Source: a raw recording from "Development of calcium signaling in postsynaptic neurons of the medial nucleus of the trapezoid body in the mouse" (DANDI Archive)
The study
The medial nucleus of the trapezoid body (MNTB) is an auditory brainstem relay of glycinergic neurons, each driven by a giant glutamatergic synapse, the calyx of Held. The authors image calcium in slices from mice aged one day to three weeks, spanning hearing onset (about day 12), during receptor agonists or electrical stimulus trains.

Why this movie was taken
It is one of many recordings made to compare receptor-linked calcium signals across ages; nobody chose it for what it shows. The slice is from a female, postnatal day 7; DHPG, an agonist of group I metabotropic glutamate receptors, was applied, but time and dose are not stored. Widefield GCaMP (variant not recorded) brightens as calcium rises. Left: fluorescence, not bleach-corrected. Right: dF/F against the first 40 s, smoothed and roughly bleach-corrected using the last 40 s (dark grey none, black -6.3%, white +18.8%), so slow or lasting changes are unreliable. Paired light and dark edges suggest movement, slowly darkening cells may be bleaching, and bands or uniform shifts may be optical. Motion is uncorrected. 100 frames, about 6 s apart, 0 to 595.3 s; every second raw frame, pixels binned 4x4. Scale not recorded; view may be rotated or mirrored.

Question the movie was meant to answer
Does fluorescence in the MNTB change during a recording with DHPG at this age, and if so when, where and in which cells?

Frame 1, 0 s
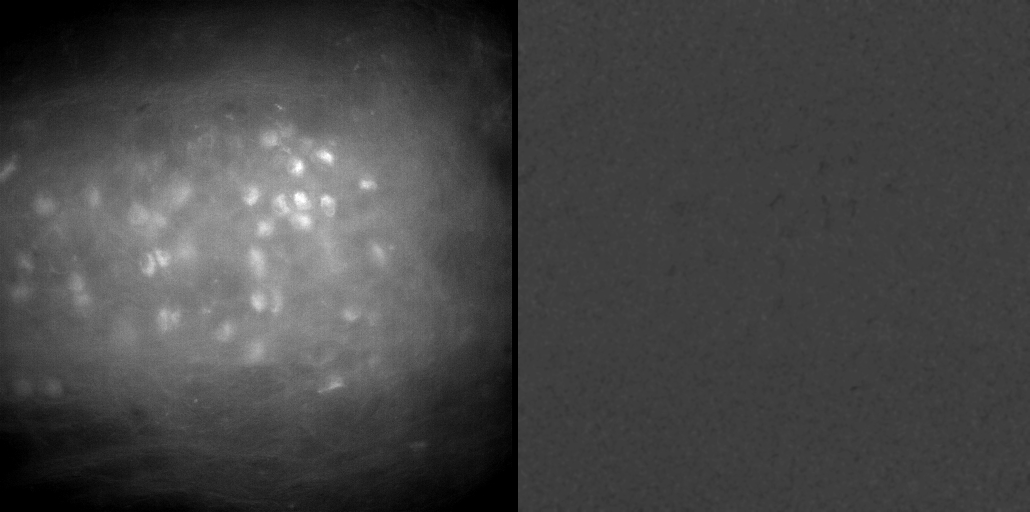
The MNTB neurons here are glycinergic relay cells, each normally driven by one calyx of Held, whose glutamate acts mainly on fast ionotropic receptors. At P7, about five days before hearing onset, the calyces are in place but still maturing. In vivo, spontaneous bursts from the cochlea drive this pathway, but a slice has lost that input. DHPG bypasses the synapse and activates mGluR1 and mGluR5 directly. In other neurons these couple through Gq and phospholipase C to IP3, which releases calcium from the endoplasmic reticulum, and can also open cation channels and promote calcium entry. Astrocytes in young brain often carry mGluR5 too, so a response need not be neuronal.

GCaMP marks a few dozen rounded cell bodies, probably principal neurons, scattered through glowing neuropil, with the brightest clustered in one part of the nucleus. Several have a dim centre, consistent with indicator kept out of the nucleus. Streaky, dimmer tissue beside the nucleus probably contains fibre tracts. Bright cells need not hold more calcium, because indicator expression and depth also set brightness. The nearly flat dF/F is expected within the reference period, so this frame gives a starting point and cannot show whether cells are already active.

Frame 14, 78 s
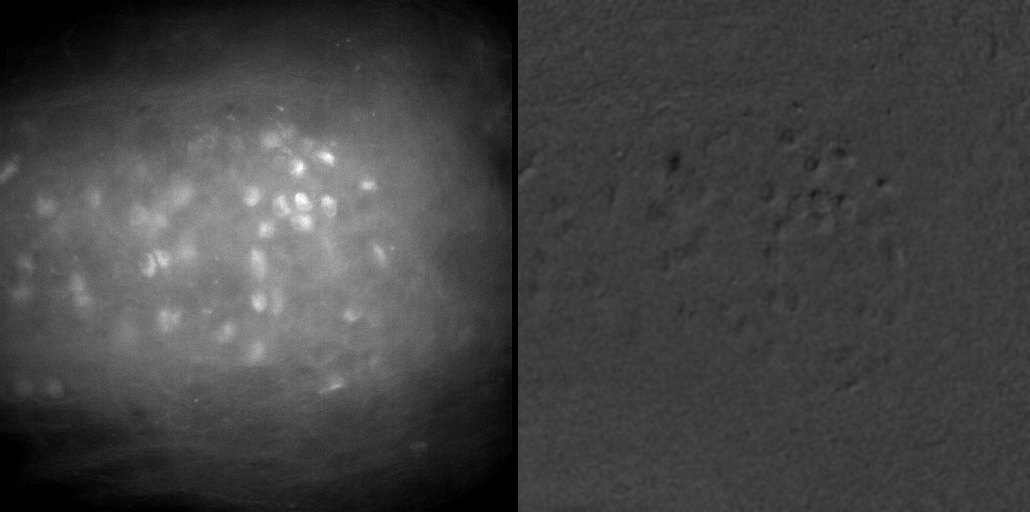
The MNTB neurons show no convincing calcium rise through 78 s: no cell body or patch of neuropil brightens as a unit. Either DHPG has not yet reached the tissue, or receptor activation is not raising somatic calcium enough for GCaMP to report; with no application time, these cannot be separated. The brightest neurons gain faint dark rims and paired edges from about 24 to 36 s, which fits slight tissue drift plus some bleaching better than signalling. The tissue on both sides of the nucleus brightens by 3 to 4% from 42 to 54 s in straight bands and is back by 60 s, while the nucleus between stays flat. Two flanks lifting equally, with no cell or fibre standing out, point to optics.

One exception is a dim, blurred spot at the nuclear margin, perhaps a deeper cell, away from the bright cluster. It loses about 2% relative to its surroundings between 42 and 54 s and stays dark without a matching light edge. Nothing beside it changes in the same way, so its calcium may have been raised during the reference period and then fallen; a local shift out of focus could look the same.

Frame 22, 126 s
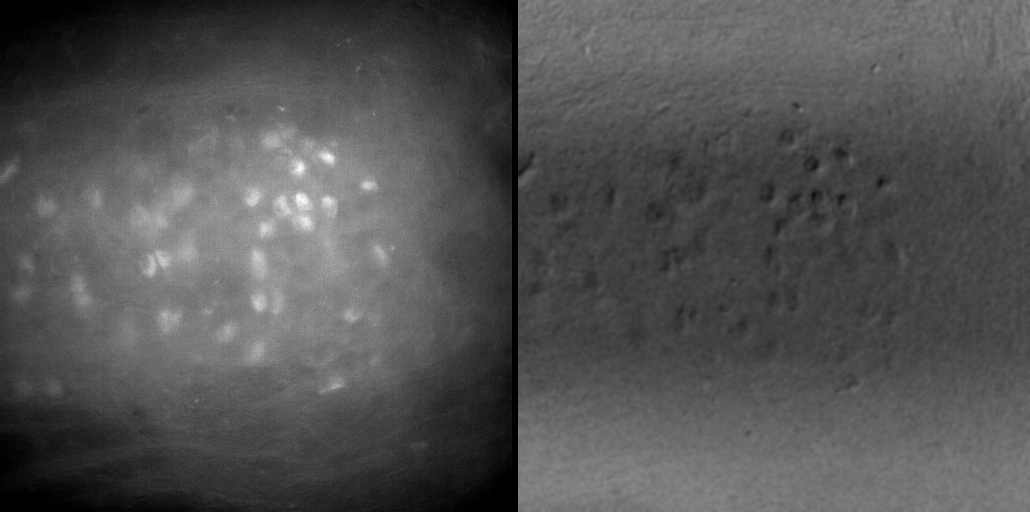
The MNTB neurons still show no convincing calcium rise through 126 s, so there is no detectable DHPG response yet. Instead, more cell bodies, in the bright cluster and elsewhere in the nucleus, gradually fall slightly below their reference level, several now across the whole soma rather than only at the rim. The darkening persists at 108 s, when the background is flat, so the shifting background does not explain it. Gradual bleaching or defocus is the simplest reading; a slow fall in resting calcium is possible, but this correction cannot establish it.

The tissue on either side of the nucleus brightens by 96 s, loses the signal by 108 s and regains it by 120 s, while the nucleus stays within half a percent of reference. Straight bands that ignore cells and fibres again point to optics, not a calcium wave.

The dim spot regains about a third of its lost signal in a single step at 108 s and then holds there. An abrupt, partial change in one cell, with its neighbours unaltered, is more like a shift between calcium levels in that cell than a field-wide change of focus, though neither is proved.

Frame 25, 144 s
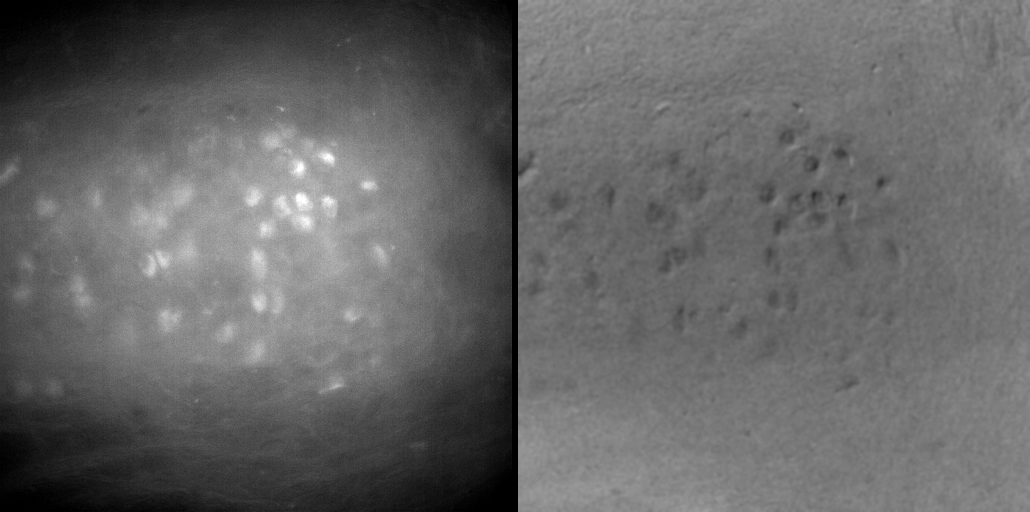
The first tissue-wide change begins now. From 132 to 144 s the nucleus climbs steadily to nearly 4% above reference after two flat minutes, and the flanks rise as well. The bright somata rise too, to nearly 3%, but lag the neuropil around them, so no principal neuron shows a rise of its own.

Unlike the earlier bands, which left the nucleus flat, this change includes it. In the same study's other P7 recordings with DHPG, a rise starts at 132 to 144 s, so it is probably tied to the start of drug perfusion. Diffuse calcium entry or release in neuropil and glia would fit, since receptor activation reaches all cells at once. So would fluorescence or another optical effect of the drug solution, because the lift is smooth, shared by nucleus and fibre tracts, and outlines no cell.

The brightest somata would be expected to lead if GCaMP in principal neurons were reporting store release. A few, including a close pair away from the bright cluster, instead stand out more strongly as dark against the brightening neuropil. Extra diffuse light, focus drift and bleaching could each contribute to that contrast.

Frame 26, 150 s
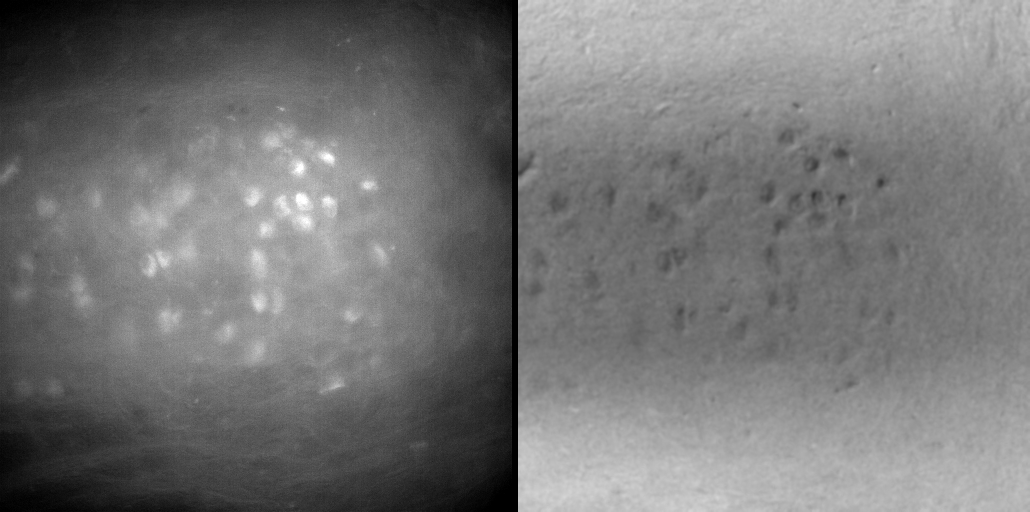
The diffuse rise continues at 150 s: the nucleus reaches about 4.5% above reference and its bright somata about 3.6%. The somata still lag the neuropil, in the bright cluster and elsewhere, so the principal neurons show no store release that stands out from the shared increase. A signal added evenly over the tissue would look the same, because a bright cell gains proportionally less from it.

The larger jump in these 6 s lies outside the main cell field: the dimmer tissue on both sides, probably including fibre tracts, climbs from about 6% to 10 or 11%. Most of that step repeats the rapid banded glow seen before the diffuse rise began, laid on top of it. Receptor activation in astrocytes or axons could in principle favour the flanks, but no individual cells or fibres light up, and no front spreads from one side to the other. The fast part is therefore probably a change in illumination or background light, which dim tissue exaggerates in dF/F, whereas the slower rise shared with the nucleus needs a separate explanation.

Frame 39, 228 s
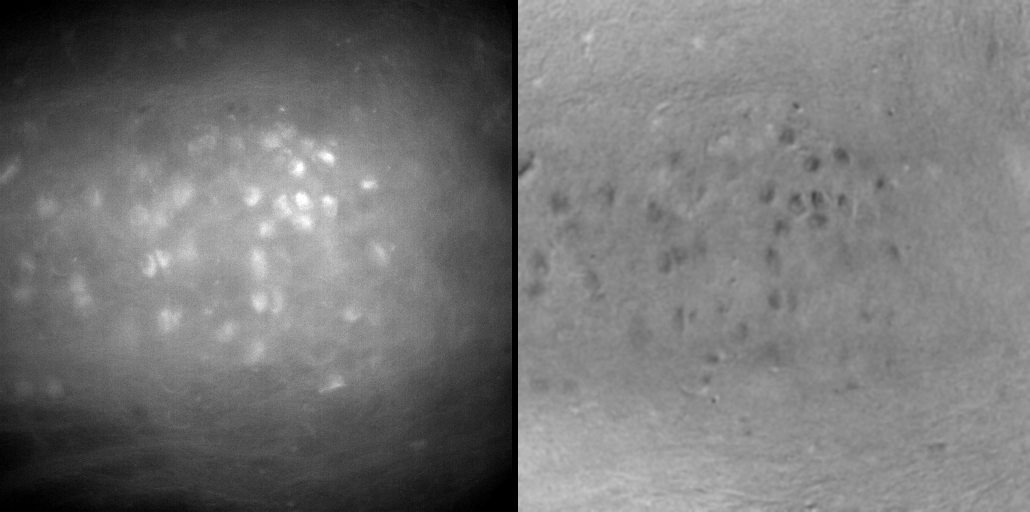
The field-wide rise continues, with a brief dip near 180 s, and carries the nucleus to about 6.6% above reference by 228 s. The bright principal neurons share it at about 5%, but lag their surroundings by a growing margin, so none reports a calcium rise of its own.

Local rises now appear in other cells. Two small spots in the flanking tissue gain by about 200 s and stand roughly 2% above their surroundings by 228 s, and faint cell bodies beside the bright cluster gain about 1.5%. These changes are cell-sized, lack dark partners and lag the diffuse rise by about a minute. A slow DHPG-driven rise in weakly labelled neurons or astrocytes is one possibility; cells drifting into focus could look the same. The dim cell at the margin takes the opposite course, fading again at 174 to 180 s and only partly recovering, which suggests its changes are its own.

Near the opposite margin of the nucleus, small dark spots with light partners and a thin curved line emerge by 192 s and strengthen, which fits local displacement better than calcium.

The extra glow of the flanks fades by 174 s, returns by 204 s and fades again by 228 s on top of the slower rise, supporting an optical source for that fast component.

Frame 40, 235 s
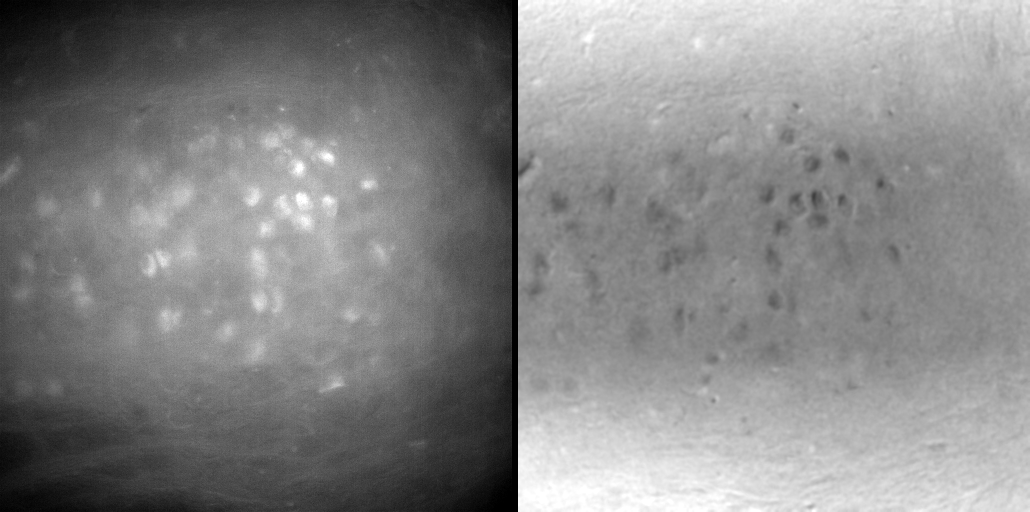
The diffuse rise holds at 235 s without further change in the nucleus, which stays near 6.6% above reference with its bright somata at about 5%. The same somata remain darker than the neuropil around them and none flashes, so there is still no somatic store release in principal neurons that could be credited to DHPG.

The large change is again in the dim tissue on both sides of the nucleus, which jumps by about 5% within one frame while the nucleus does not follow. Glia or axons responding on both sides at once would be expected to show some individual cells or fibres, or a spreading front. Neither appears, and this fast glow has already come and gone several times, so changing background light remains the better reading for it.

The two small spots in the flanking tissue persist above the raised background, and the faint cell bodies beside the bright cluster keep their lead over their surroundings even though the bands make them harder to see. A rise that survives these abrupt background changes belongs to the cells themselves or to their focus. The paired spots near the opposite margin hold their pattern, as displaced structures would.

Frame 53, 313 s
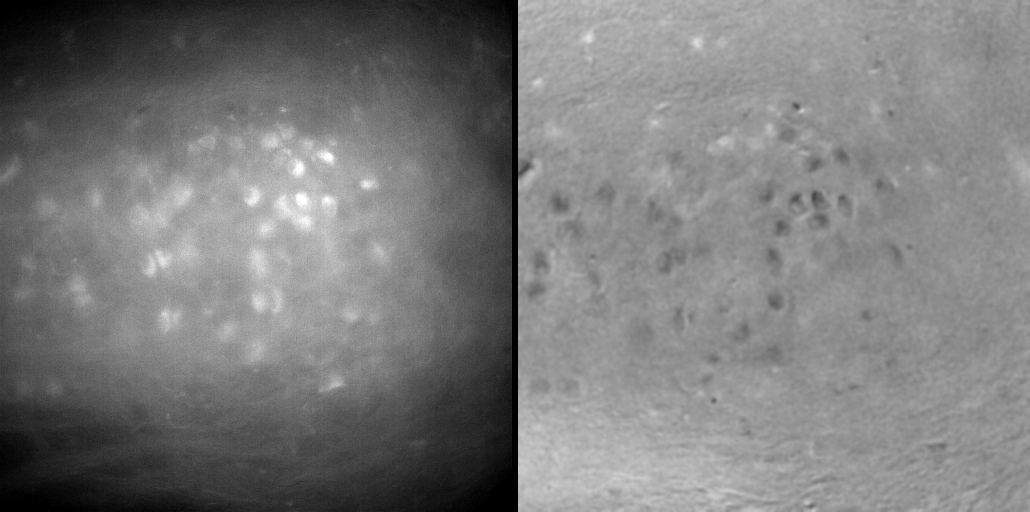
The tissue-wide rise reaches a plateau: the nucleus holds at 7 to 7.5% above reference from about 250 to 313 s, with its bright somata near 6%. The somata still trail the neuropil and none flashes, so the principal neurons show no store release beyond the shared increase. Nucleus and dim flanks have gained a similar absolute amount of light, as diffuse light spread over the tissue would give; a response confined to the strongly labelled somata would not.

Dimmer cells give a stronger hint of a cellular response. The two spots in the flanking tissue climb to about 3% above their surroundings and the faint bodies beside the bright cluster to about 2.5%, while several more roughly cell-sized spots appear on that side. A slow, sustained calcium rise in weakly labelled neurons or astrocytes, perhaps driven by DHPG, would fit. In the olfactory bulb nearly all astrocytes aged P7 to P10 answer DHPG (PMC13522448). A slow focus change could still sharpen some cells, although overall image sharpness alters little over these minutes.

The dim cell at the nuclear margin brightens briefly at 259 s, alone, then returns to its lower level: the clearest brief event in a single cell so far.

The fast flank glow fades at 259 s, partly returns at 301 s, peaks at 307 s and fades by 313 s, leaving the slower rise in place.

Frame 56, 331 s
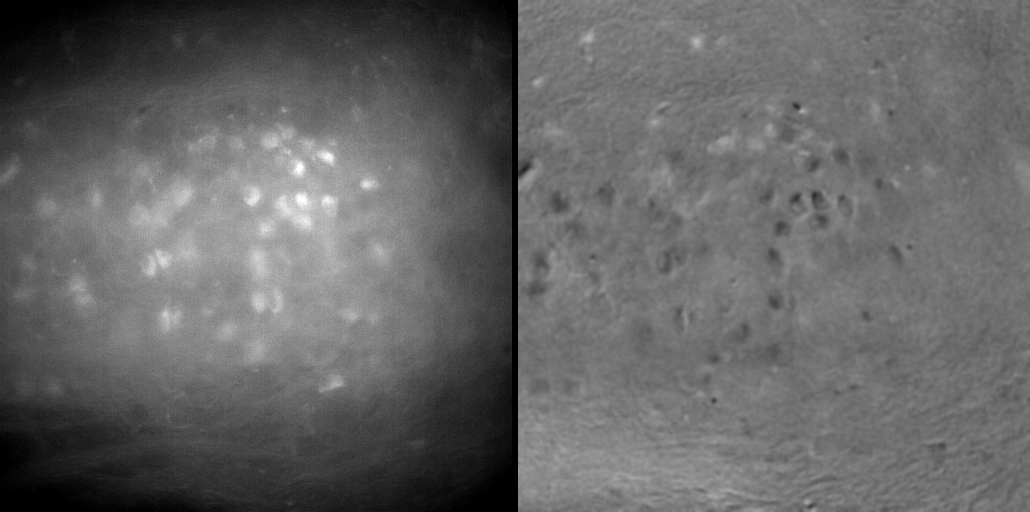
The tissue-wide rise begins to subside. Between 313 and 331 s the nucleus falls from about 7.6 to 5% above reference, and neuropil, fibre tracts and bright somata fall together. The plateau lasted several minutes and ends smoothly, and the other P7 recordings with DHPG also begin falling between 313 and 331 s, so this is probably washout. Receptors disengaging, or the drug solution's own optical effect leaving with it, would both give this course. The bright principal neurons stay above reference but below the surrounding neuropil, and none flashes, so there is still no separate somatic store release to credit to DHPG.

The faint cell bodies beside the bright cluster and the small spots in the flanking tissue do not fall with the field. Relative to their surroundings they hold or gain slightly, the two flank spots standing about 3.5% above it by 331 s. Calcium in weakly labelled cells could outlast the drug for a time; a focus shift would also be independent of the background. Astrocytes elsewhere can show mGluR5-dependent slow calcium oscillations (PMC3893197), but these cells show no separate flashes or spread to neighbours.

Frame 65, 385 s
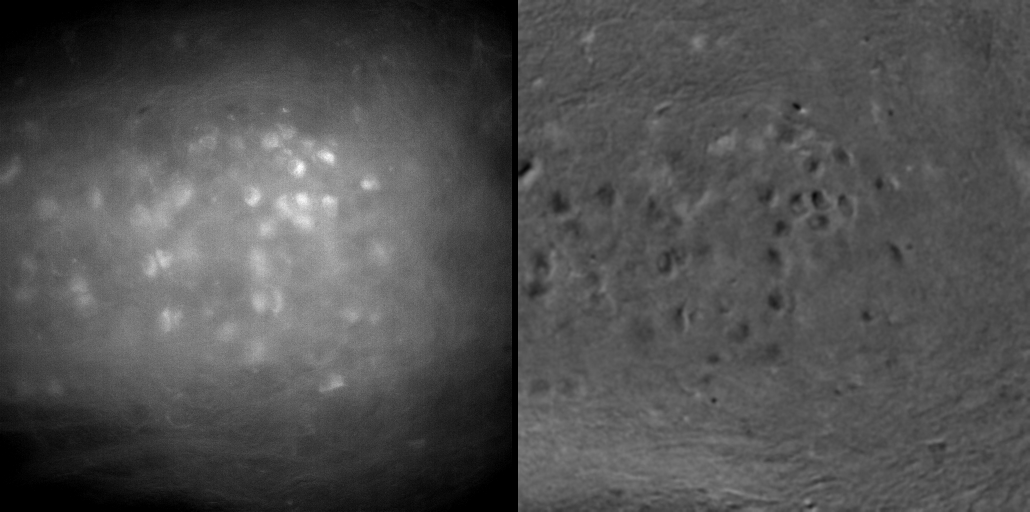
The diffuse signal keeps draining from the tissue: the nucleus falls from about 4.4% above reference at 337 s to 1.8% at 385 s, steeply at first and then slowly. A smooth return after a several-minute plateau is what drug washout would produce, whether the signal came from calcium in neuropil and glia or from the drug solution itself. The bright principal neurons descend with it and a minority cross below reference, but their lag behind the neuropil hardly changes. Their reading therefore falls mainly because the shared signal is leaving, with no sign of a separate calcium event.

The weakly labelled cells also begin to fade, later than the field. The two spots in the flanking tissue peak at about 331 to 343 s, around 3.5% above their surroundings, and lose some of that by 385 s; the faint bodies beside the bright cluster decline too. Calcium falling slowly after the drug leaves would fit. Overall image sharpness and position change little over this interval, which weakens refocusing as the explanation without excluding it for deeper cells.

Both flanks brighten at 337 s, fade by 349 s, brighten again from 361 to 373 s and fade by 385 s, with no spreading front or responding cells, so this fast glow still looks optical.

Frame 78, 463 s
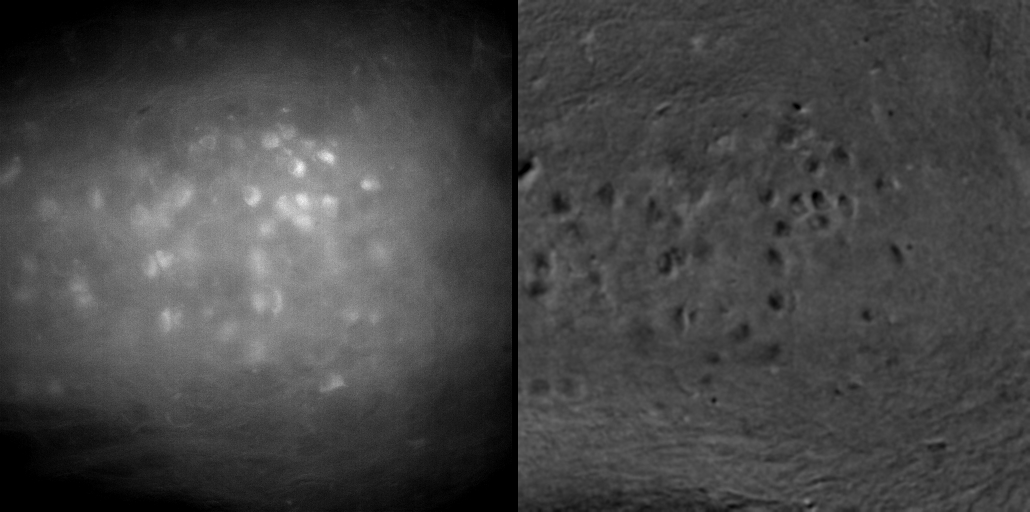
The tissue-wide signal completes its return: the nucleus falls from about 1.7% above reference at 391 s to baseline by about 440 s and stays near it. Most bright somata drop below reference as the shared signal leaves them, exposing the deficit relative to neuropil that has been building since the second minute. None flashes, so no somatic store release can be credited to DHPG. Because the late baseline is fixed by the bleaching correction, these small negative values cannot establish a fall in resting calcium.

The weakly labelled cells keep losing part of their earlier gain. The two spots in the flanking tissue settle near 2 to 2.5% above their surroundings and the faint bodies beside the bright cluster near 1 to 2%. A modest calcium rise subsiding after drug washout would follow this course, but a complete return is not seen; slow focus change or movement could explain the remainder.

Both flanks brighten at 397 s, fade by 409 s, brighten again from 421 s, fade by 451 s and brighten once more at 457 s, with no responding cells or spreading front. That rapid glow carries on after the slow rise has gone, again marking it as a separate and probably optical process.

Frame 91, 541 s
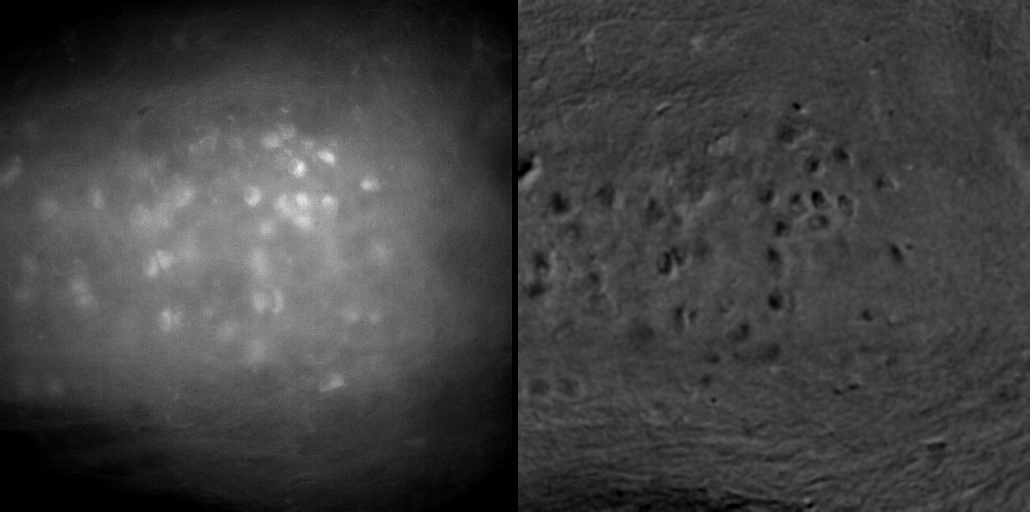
One cell changes abruptly while the rest of the nucleus rests. The dim cell at the nuclear margin, dark since about the first minute, returns to its starting brightness between 469 and 475 s and stays there through 541 s. The change is cell-sized, completes between consecutive frames and leaves its neighbours unaltered. A jump from low to sustained high calcium in one spontaneously active cell is probably the best account, since drift or refocusing should disturb nearby cells too; an object moving within the tissue is not excluded. The diffuse signal is already back at baseline, so DHPG is not an obvious trigger.

The bright principal neurons show no calcium rise. The same somata stay about 1% below reference, with nearly constant outlines, and none flashes or recovers. A slowly deepening deficit looks more like focus offset or accumulated bleaching than ongoing signalling, although a lasting fall in resting calcium is not excluded.

The two flanking spots hold about 2% above their surroundings and the faint bodies beside the bright cluster remain lighter by 1 to 2%, so their decline has largely levelled off.

Both flanks glow at 481 s and again at 523 s, each time for about one frame, again without responding cells, which keeps favouring optics.

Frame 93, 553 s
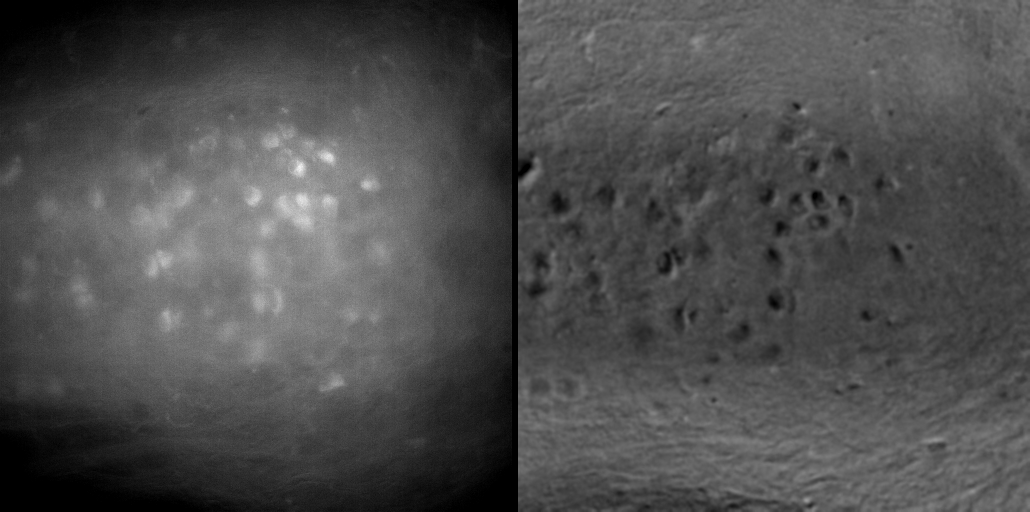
The MNTB principal neurons still show no calcium rise at 553 s: the same somata, in the bright cluster and across the nucleus, keep their small deficit and outlines, and none flashes or recovers. The marginal cell that jumped in brightness at 475 s stays close to its starting level, so whatever raised its signal is sustained rather than a brief transient.

The dim tissue on both sides of the nucleus brightens together by 547 s and holds at 553 s, while the nucleus changes hardly at all. Axons or glia answering DHPG on both sides at once should show some individual fibres or cells, or a spreading front. Instead, the fibre-tract texture lifts evenly, as in earlier episodes, so added background light remains likelier. The two spots in the flanking tissue rise with their surroundings rather than independently, and the faint bodies beside the bright cluster keep the modest lead they already had, so neither adds evidence of a late response in weakly labelled cells.

